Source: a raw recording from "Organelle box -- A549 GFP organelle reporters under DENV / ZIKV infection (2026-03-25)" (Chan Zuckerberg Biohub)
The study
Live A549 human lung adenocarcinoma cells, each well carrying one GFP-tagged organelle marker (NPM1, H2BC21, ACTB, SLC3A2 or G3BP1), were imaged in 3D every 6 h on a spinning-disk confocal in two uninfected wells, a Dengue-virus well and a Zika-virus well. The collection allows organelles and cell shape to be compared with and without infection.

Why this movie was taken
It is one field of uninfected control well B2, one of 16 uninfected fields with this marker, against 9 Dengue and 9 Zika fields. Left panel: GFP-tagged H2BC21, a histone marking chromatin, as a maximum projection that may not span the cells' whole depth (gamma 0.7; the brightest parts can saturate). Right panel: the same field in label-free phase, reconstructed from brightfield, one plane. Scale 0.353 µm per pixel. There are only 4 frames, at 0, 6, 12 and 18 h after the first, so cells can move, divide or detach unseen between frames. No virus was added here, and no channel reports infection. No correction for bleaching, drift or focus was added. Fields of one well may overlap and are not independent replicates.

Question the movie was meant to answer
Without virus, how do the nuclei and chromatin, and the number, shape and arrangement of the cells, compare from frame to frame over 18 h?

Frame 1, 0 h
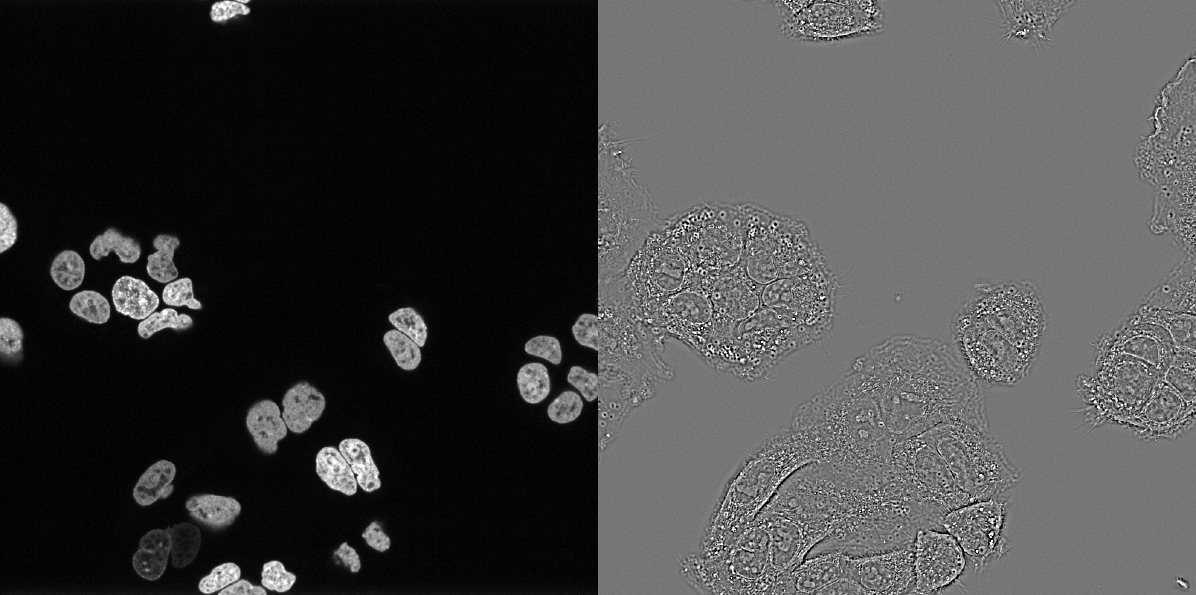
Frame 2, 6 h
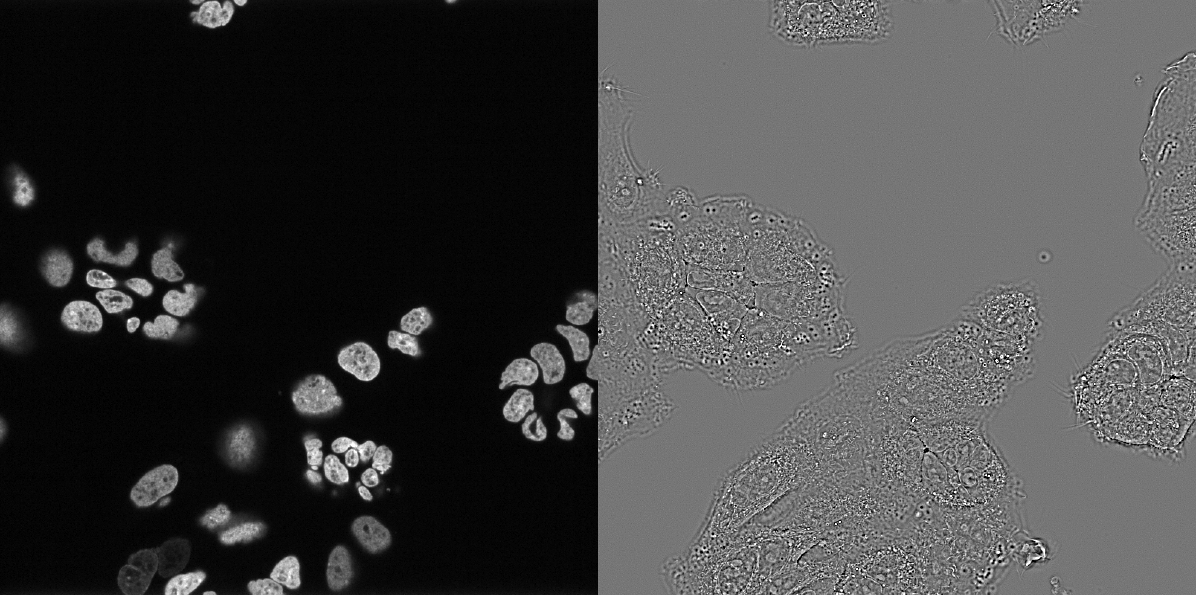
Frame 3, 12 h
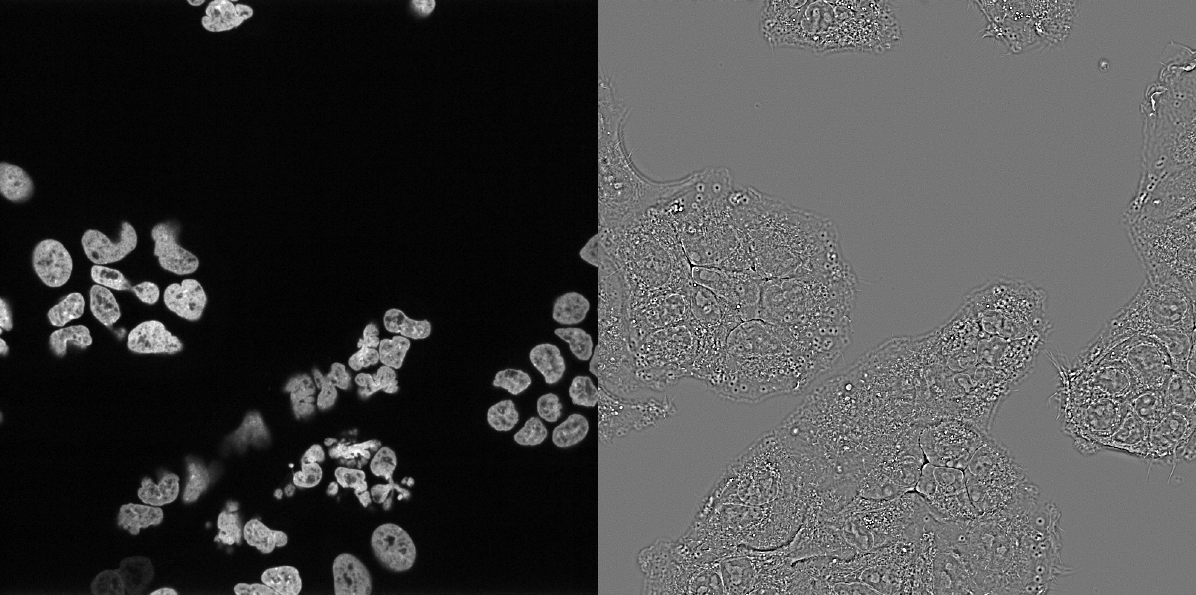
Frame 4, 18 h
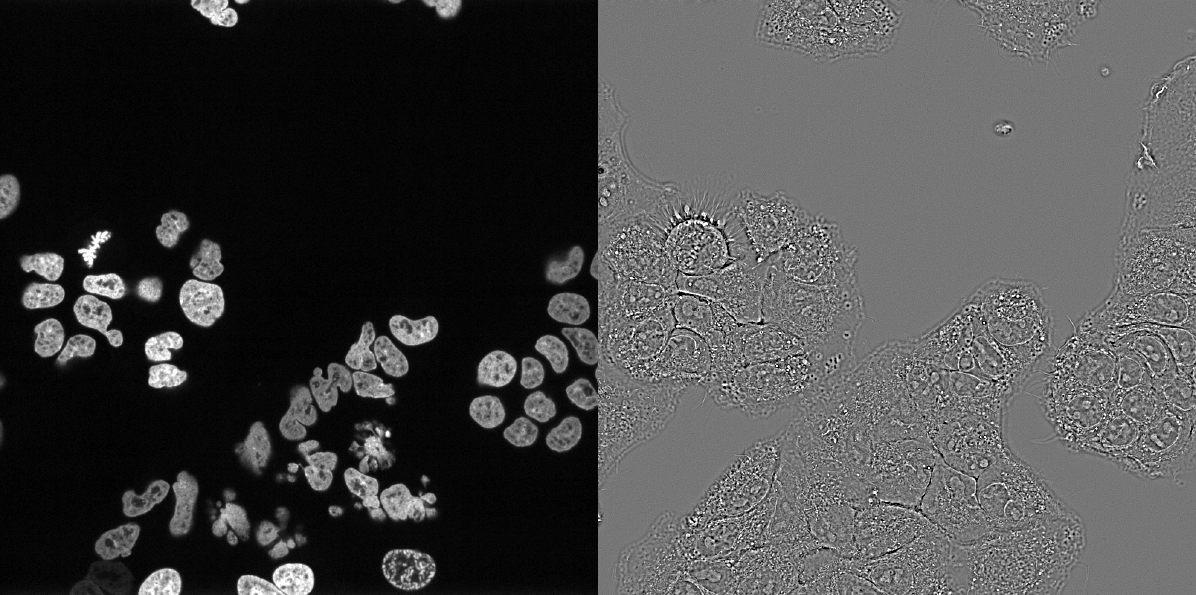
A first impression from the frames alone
Presumed new daughter nuclei keep fragmenting for about 12 h with no visible second mitosis. Seen: one elongated nucleus at 0 h, two ragged nuclei without clear nucleoli at 6 h, lobed nuclei with satellites at 12 h, two groups of buds and micronuclei at 18 h. Daughters of a normal division round up and regain nucleoli over this time, as the edge pair in the same island does. Worsening after exit suggests a nuclear envelope or cytoskeletal defect acting in interphase: weak lamina, microtubule or actin pulling, or unresolved DNA links drawing chromatin out. A rapid second mitosis or neighbours moving in during the gaps remains possible.

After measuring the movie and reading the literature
Two presumed sister nuclei look increasingly broken up
In one uninfected field of lung cancer cells, a nucleus was replaced by two that looked more broken up in later pictures, but this is a single event, seen every six hours near the edge of the imaged depth, so breaking up between divisions is possible and not proved.

What cannot be settled comes first. Whether the two nuclei broke up further after division needs the z-planes, and whether they divided again needs frames closer than 6 h. Neither is available. Only 1 pair shows the full sequence.

In the lower island one nucleus at 0 h is replaced by two bodies at 6 h with the same total GFP (482 and 481). A division is the likely reading; no mitotic figure was caught. Two centres persist. Pieces of the pair number 2 at 12 h and 7 at 18 h at a mid threshold (t80), 2 and 5 at t55, but 2 and 2 at t40 (with a neighbour's bodies removed after). The 12 to 18 h change is thus visible and threshold-dependent: some pieces may be lobes of one folded nucleus.

The earlier step is weaker. At 6 h the pair is among the blurriest objects in the softest frame of this movie (0.166 and 0.156, median 0.237), so absent nucleoli mean little. Blurring the 12 h image to that sharpness gives about the same solidity and no extra piece. The 6 to 12 h worsening is therefore not demonstrated. At 18 h the pieces are again soft, and the right group has lost about 40% of its t80 GFP, as if part had left the sampled depth. The projection could have produced some of the picture. It is not easily all of it: blurring removes few of the 18 h pieces.

Controls support the contrast but make the event rare. The edge pair remains two smooth bodies, and a lobed pair at left opens out. In the other movies 0 of 7 followed divisions gave two worsening daughters. One young-looking nucleus in a Zika field did become and stay ragged, which is only a partial likeness.

No second ordinary division is visible, since two groups and not four are seen. A defective one remains open for the right group, whose two main bodies are nearly equal, though phase suggests one shared cell.

The cause is untested. Fragmentation shortly after mitosis or in interphase is already known after myosin-phosphatase loss, with rupture in A549 (PMC5527285), and interphase blebs typically form within 12 h of mitosis in MEFs (PMC13761373). The record says nothing on it. What is left as new is at most one apparent spontaneous case in untreated A549. I put real post-mitotic worsening at 0.45 and the novel reading at 0.22.

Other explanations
1. Sampled depth or optical slicing of a folded nucleus: about 0.25 as sole cause. For: soft edges at 6 and 18 h, joining at t40, right-group GFP loss, nuclei in DENV_6 that almost vanish at 6 h and return in part. Against: in-plane blur does not erase the 18 h pieces. The decisive test, original z-planes, could not be run.
2. Damage made in the first mitosis (laggards, bridges), only later resolved as pieces spread: about 0.15. For: a neighbouring cluster is multi-micronucleated at 6 h. Against: no separate piece resolved in this pair at 6 h, which is weak because of focus.
3. A second, defective mitosis, mainly in the right daughter between 12 and 18 h: about 0.1. For: two nearly equal bodies at 18 h (118 and 113 at t80). Against: they seem to share one outline; left group has no such split. Unseen because of 6 h gaps.
4. Neighbours moved in or lineage wrong: about 0.04. Positions and GFP argue against; small neighbour bodies do lie close by.
5. Apoptosis: about 0.01. Pieces are not abnormally bright and phase shows no shrunken or blebbed cell.

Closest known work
Nearest: PMC5527285, opened, passages read. Same: nuclei 'appeared to fragment shortly after the completion of mitosis', and removing ROCK inhibitor fragmented interphase nuclei without mitosis; depletion ruptured nuclei in A549 among other lines. Differs: there PPP1R12A or PPP1CB was depleted and envelope and live markers were used. Left as new here: at most one apparent spontaneous case in untreated A549.
PMC13761373, opened, passages read: blebs form from normal interphase nuclei, typically within 12 h after mitosis, in MEFs. Same timing; single blebs, not clusters of pieces.
PMC2851613, opened, passages read: H2B-GFP HeLa under hydroxyurea; micronuclei after mitosis, buds from bridges or in interphase.
PMC3206950, opened, passages read: interphase budding coupled to cytoplasmic blebbing in COLO 320DM.
PMC12611788, not opened, abstract only: microtubule forces damage nuclei in LMNA cardiomyopathy.

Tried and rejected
My first piece counts at 12 h included a neighbour body and are corrected. My first GFP comparison (355 to 398, 428 to 303) mixed thresholds and is replaced by t80 sums. Drift: GFP shifts are a few pixels; the large 12-18 h phase shift is a failed registration. In-plane blur as the full explanation: rejected for 18 h, not rejected for 6 to 12 h. GFP rise from 481 to about 808 (6-12 h) as DNA replication: rejected, since the edge pair also doubles (402 to 839) and depth may change both. Virus against control: not attempted, few fields and no infection channel. Whole-field small-body counts: too focus-dependent to use.

